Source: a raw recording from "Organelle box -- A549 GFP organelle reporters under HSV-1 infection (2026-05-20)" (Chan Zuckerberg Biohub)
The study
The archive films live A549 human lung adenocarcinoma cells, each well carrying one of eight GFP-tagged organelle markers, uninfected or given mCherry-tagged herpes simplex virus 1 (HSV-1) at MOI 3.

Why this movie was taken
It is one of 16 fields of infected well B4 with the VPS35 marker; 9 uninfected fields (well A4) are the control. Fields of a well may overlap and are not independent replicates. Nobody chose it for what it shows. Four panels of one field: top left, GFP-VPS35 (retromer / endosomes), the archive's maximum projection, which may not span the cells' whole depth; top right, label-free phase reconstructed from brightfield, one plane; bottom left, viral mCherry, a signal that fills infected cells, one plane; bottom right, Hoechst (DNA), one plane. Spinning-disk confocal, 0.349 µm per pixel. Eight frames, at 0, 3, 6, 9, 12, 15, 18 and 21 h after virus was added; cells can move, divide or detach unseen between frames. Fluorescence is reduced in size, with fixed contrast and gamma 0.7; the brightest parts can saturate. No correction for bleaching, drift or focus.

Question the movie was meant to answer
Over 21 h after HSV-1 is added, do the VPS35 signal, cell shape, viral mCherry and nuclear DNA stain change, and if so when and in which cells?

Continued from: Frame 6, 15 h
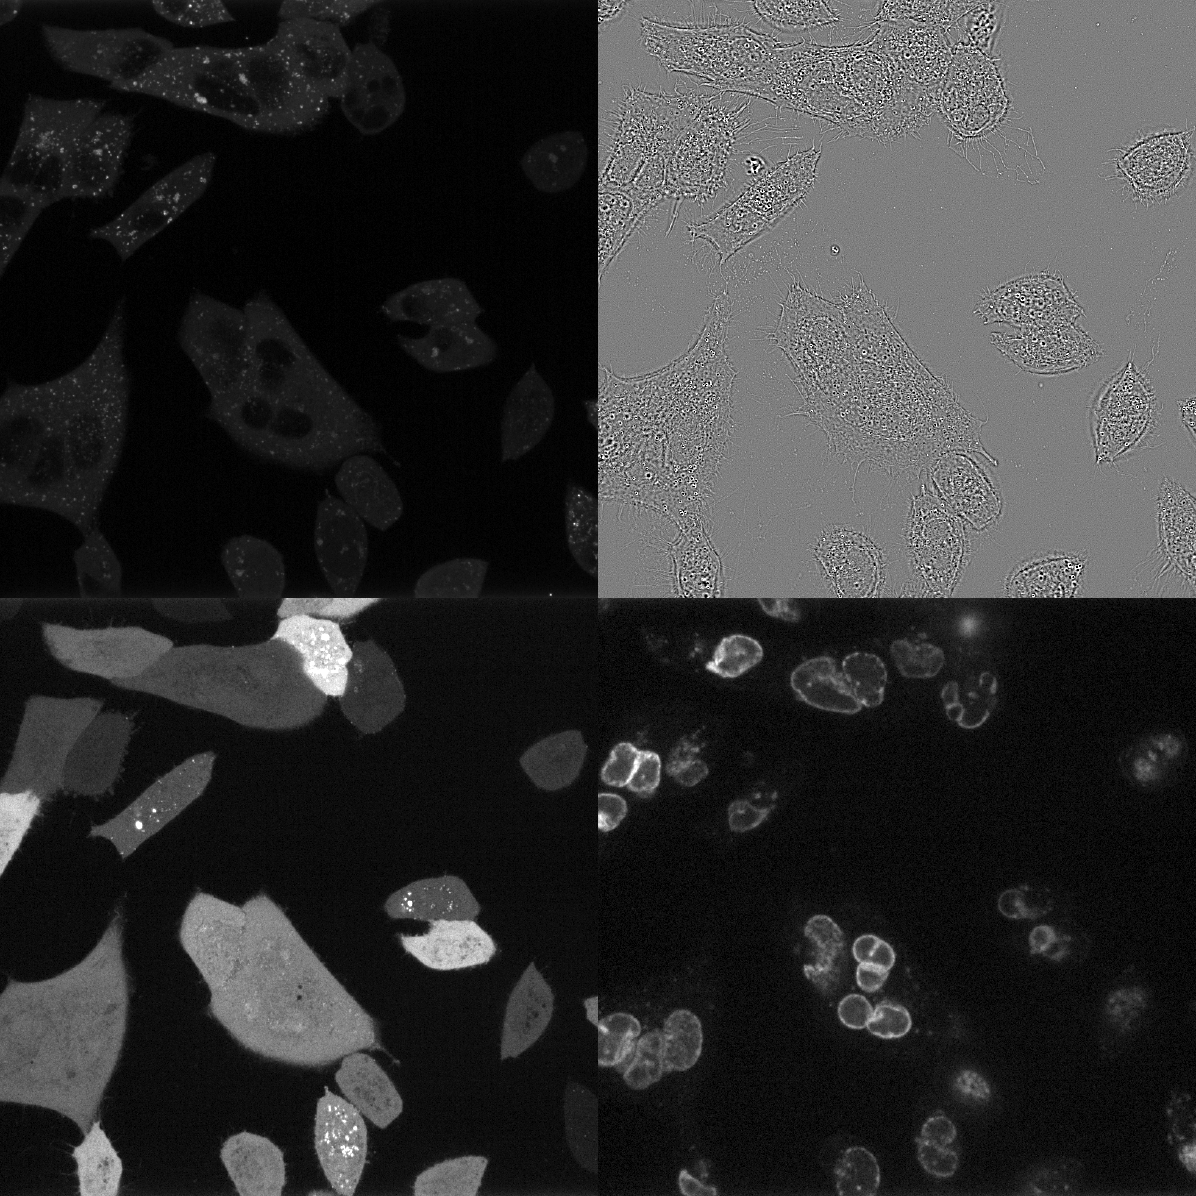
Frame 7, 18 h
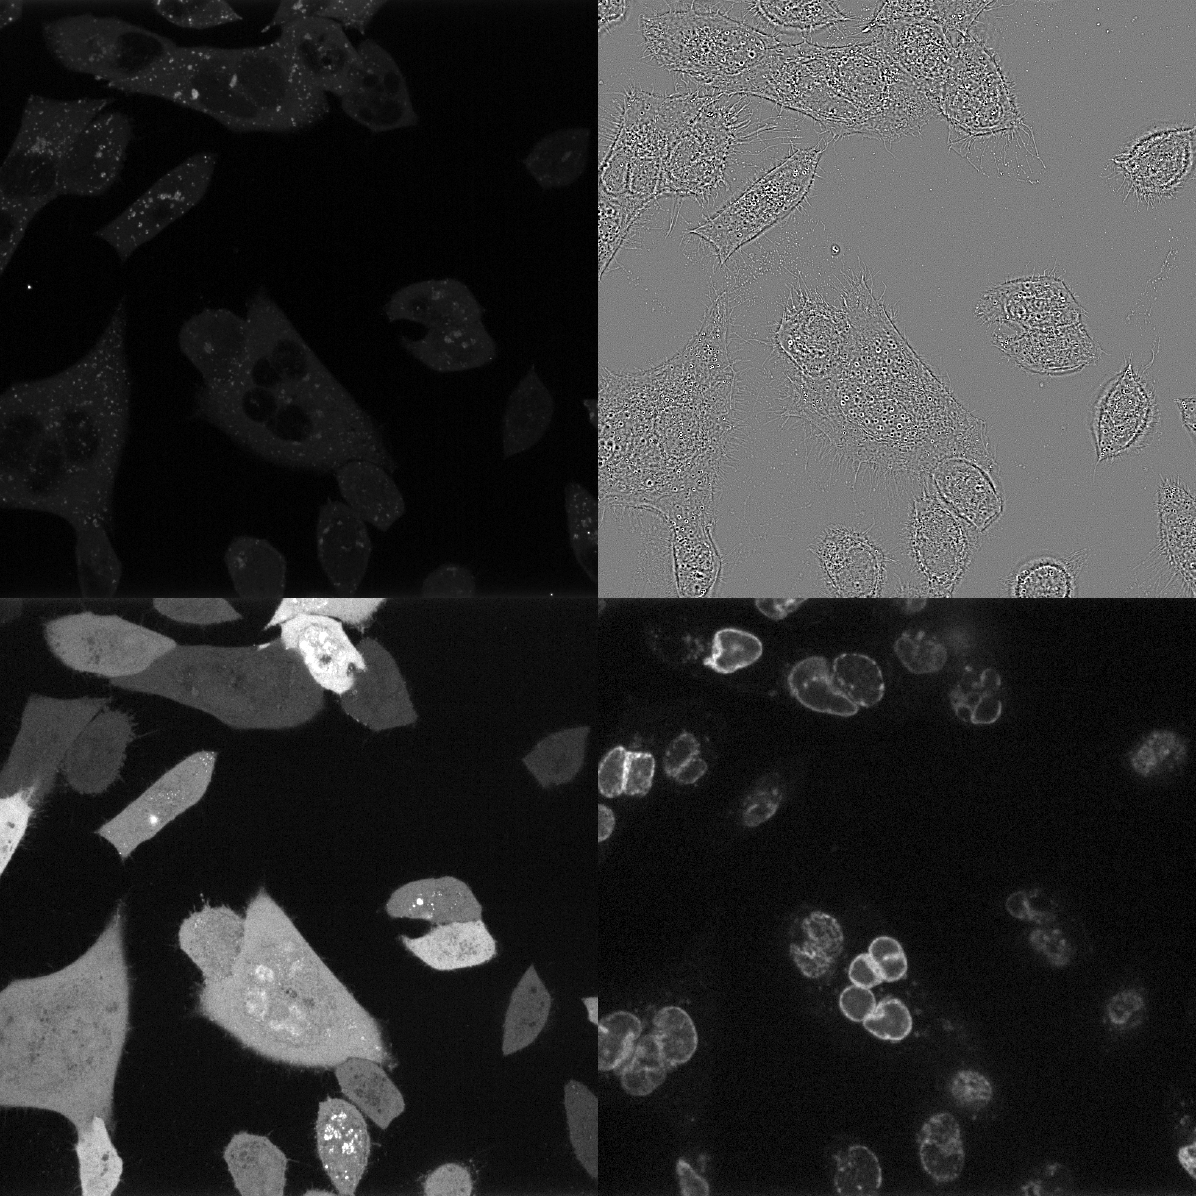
A few infected cells are concentrating mCherry in their nuclei. In the multinucleate cell, patches faintly visible at 15 h have brightened into clusters and partial rings over its Hoechst-rimmed nuclei, and the brightest cell's strongest signal also overlies its nucleus. The reporter is probably collecting in or around replication compartments, or entering altered nuclei. This is not general: in most other cells, including the lower-left field, nuclei are about as bright as cytoplasm. Some earlier mCherry spots also overlie nuclei, so they need not be degradative compartments.

The multinucleate cell's neighbour has drawn into a separate lobe, dimmer across a clear border, which confirms that the two have stayed unfused while the multinucleate cell overtook it in reporter. The lower-left field remains even around several nuclei, still consistent with a syncytium.

The upper-left cells now have fewer coarse VPS35 puncta, and one has contracted, leaving fibres; a lower-edge cell has rounded. The detached cell keeps puncta while its diffuse mCherry nearly doubles; its brightest spots become fewer, though fainter ones increase. Endosomal change thus remains cell-specific.

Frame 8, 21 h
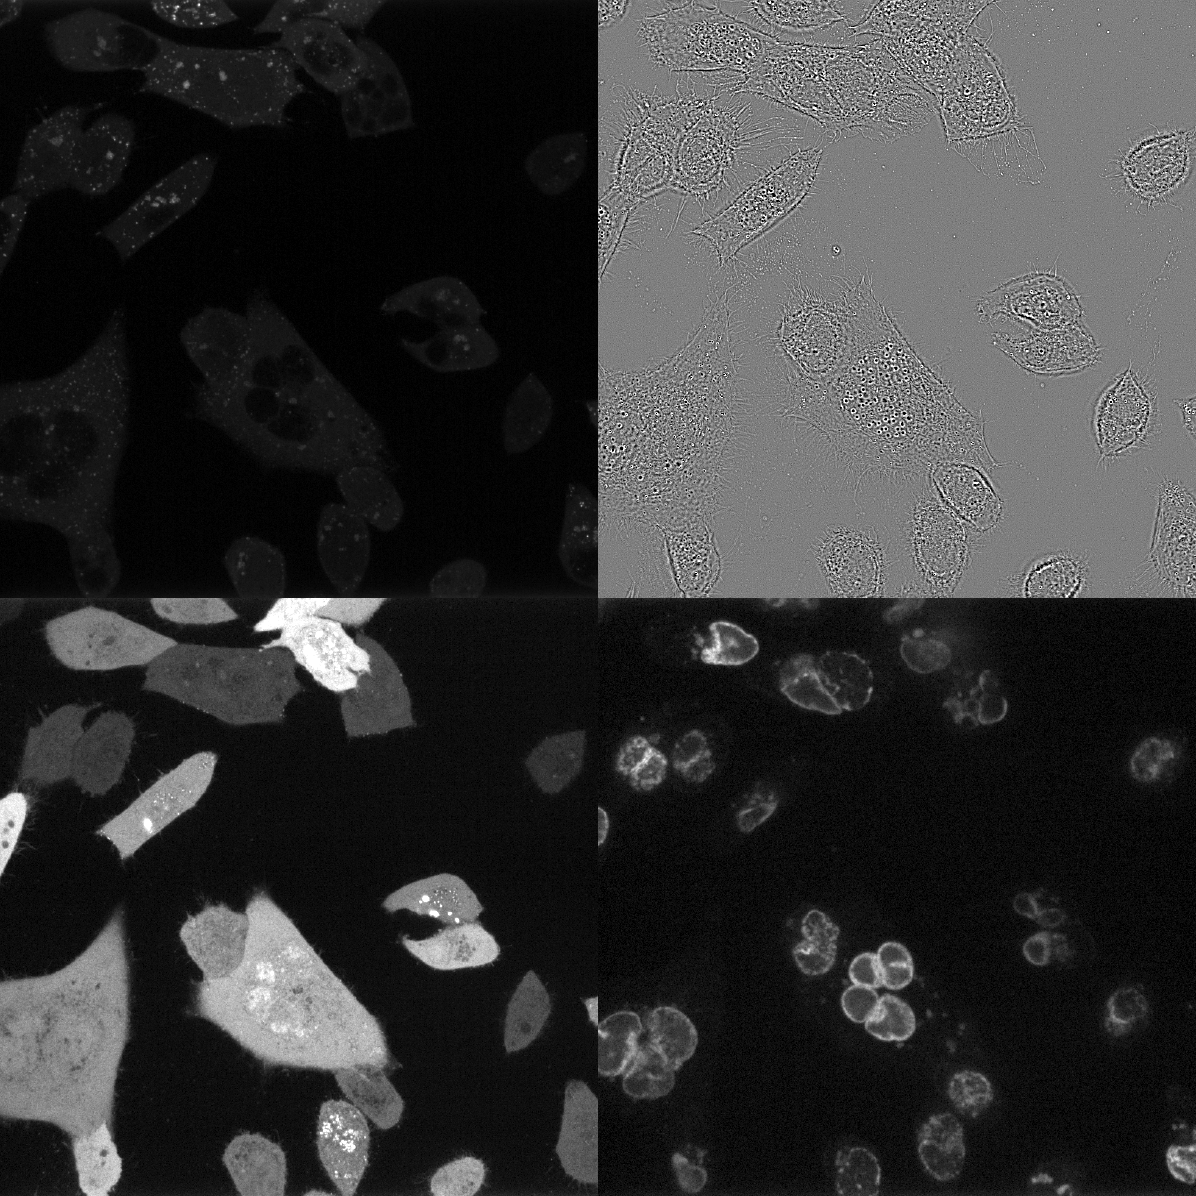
Infected cells continue to remodel their nuclei yet still retain diffuse mCherry, which argues against widespread membrane rupture. The clearest new change is in the contracting left-hand cells, where smooth Hoechst rims have become coarse and granular. The pair's upper nucleus now appears as two or more small rings. The lower one's hollow, rimmed part and the divided nucleus beside the brightest cell had appeared earlier. Chromatin displacement by replication compartments, nuclear breakdown or a shifted focal plane could contribute.

The multinucleate cell keeps granular mCherry over its intact Hoechst rims. Dense ring-like bodies in phase, already present at 18 h, now fill the outline of its nuclear cluster and are sparse in the surrounding cytoplasm, so they probably lie within or against the nuclei and may be nuclear inclusions; one plane cannot exclude vacuoles above or below. In HSV-1-infected HeLa cells, label-free optical contrast also changes strongly in the nucleus late in infection (PMC6249643). Its border with the dimmer neighbour is sharper, as separate cells would show.

Bright mCherry spots have multiplied in the pair's upper member and again in the detached cell, so the 18 h decline of its brightest spots was not lasting. The upper suspected syncytium and left-hand cells have contracted, but retain coarse VPS35 puncta; the multinucleate cell remains mostly haze. Retromer's endosomal association thus still varies among infected cells.

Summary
VPS35 normally helps retromer recycle membrane proteins from endosomes. At 0 h these A549 cells were mostly spread, with many VPS35 puncta and no detectable mCherry. By 3 h they were contracting, and viral expression was just detectable in a few. By 6 h the sheet had broken up, its cover falling from about 60% to 33% of the field, and at 9–12 h mCherry spread to most cells, probably reflecting uneven viral dose or timing. Hoechst-stained chromatin moved into rims around dark interiors, first in two nuclei at 6 h and in many by 12–15 h, as expected if viral replication compartments push host DNA outward (PMC6832731). Some cells re-spread by 12 h. Two upper cells had probably fused by 6 h and lower-left cells in steps at 12 and 15 h, whereas the multinucleate cell and its neighbour stayed separate. From 15–18 h mCherry patches formed over the multinucleate cell's nuclei. VPS35 puncta became generally fewer and dimmer, and coarser in some cells. Diffuse mCherry persisted at 21 h, arguing against widespread membrane rupture.

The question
Largely answered for this field. Viral mCherry clearly rises, in a few cells at 3–6 h and most by 9–12 h, with late starters at 15 h. Nuclear DNA clearly reorganises from 6 h, mostly by 12–15 h. Cell shape changes at 3–6 h, including in cells without detectable mCherry. VPS35 puncta decline unevenly: the detached cell keeps puncta while expressing mCherry, whereas the multinucleate cell is mostly haze by 12–15 h. The 0, 6, 12 and 21 h frames show this best. In three uninfected fields, cells spread instead, mCherry stayed at background, nuclei kept ordinary texture, and puncta standing out from the local haze kept nearly constant density (at most 9% lower); here their density fell by about 38%. Mean VPS35 signal fell about 61% here but 24–28% in the uninfected fields, so bleaching alone is unlikely to explain it. These changes therefore go with infection, and a second field of the infected well agrees. But each condition is one well, and thickness and focus still affect VPS35.

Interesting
1. In the multinucleate cell, mCherry rose late, clearly at 12 h, and its clustered nuclei then enlarged similarly with strong Hoechst rims by 15 h. Shared cytoplasm may coordinate replication while diluting reporter. Sure of the shared change, unsure of the cause. Stain for ICP8 and viral DNA, comparing cells with one and several nuclei.

2. At the lower left, an mCherry-negative cell joined an even field by 12 h and a remaining border vanished by 15 h, leaving clustered large nuclei. This suggests a syncytium; moderately sure, because at the multinucleate cell equal reporter levels could have been misread as fusion. Film more often with a membrane dye, and bleach one side to test for reporter exchange.

3. mCherry formed bright spots in a few cells from 9 h, some over nuclei, and nuclear patches in the multinucleate cell, whose nuclear outline also filled with ring-like phase bodies by 18–21 h. The mCherry could be aggregates, degradative compartments or reporter at replication compartments; in the detached cell its spots do not match VPS35 puncta. Sure of the pattern, unsure of its identity. Take z-stacks with LAMP1, ICP8 and nuclear-envelope labels, and identify the mCherry construct.

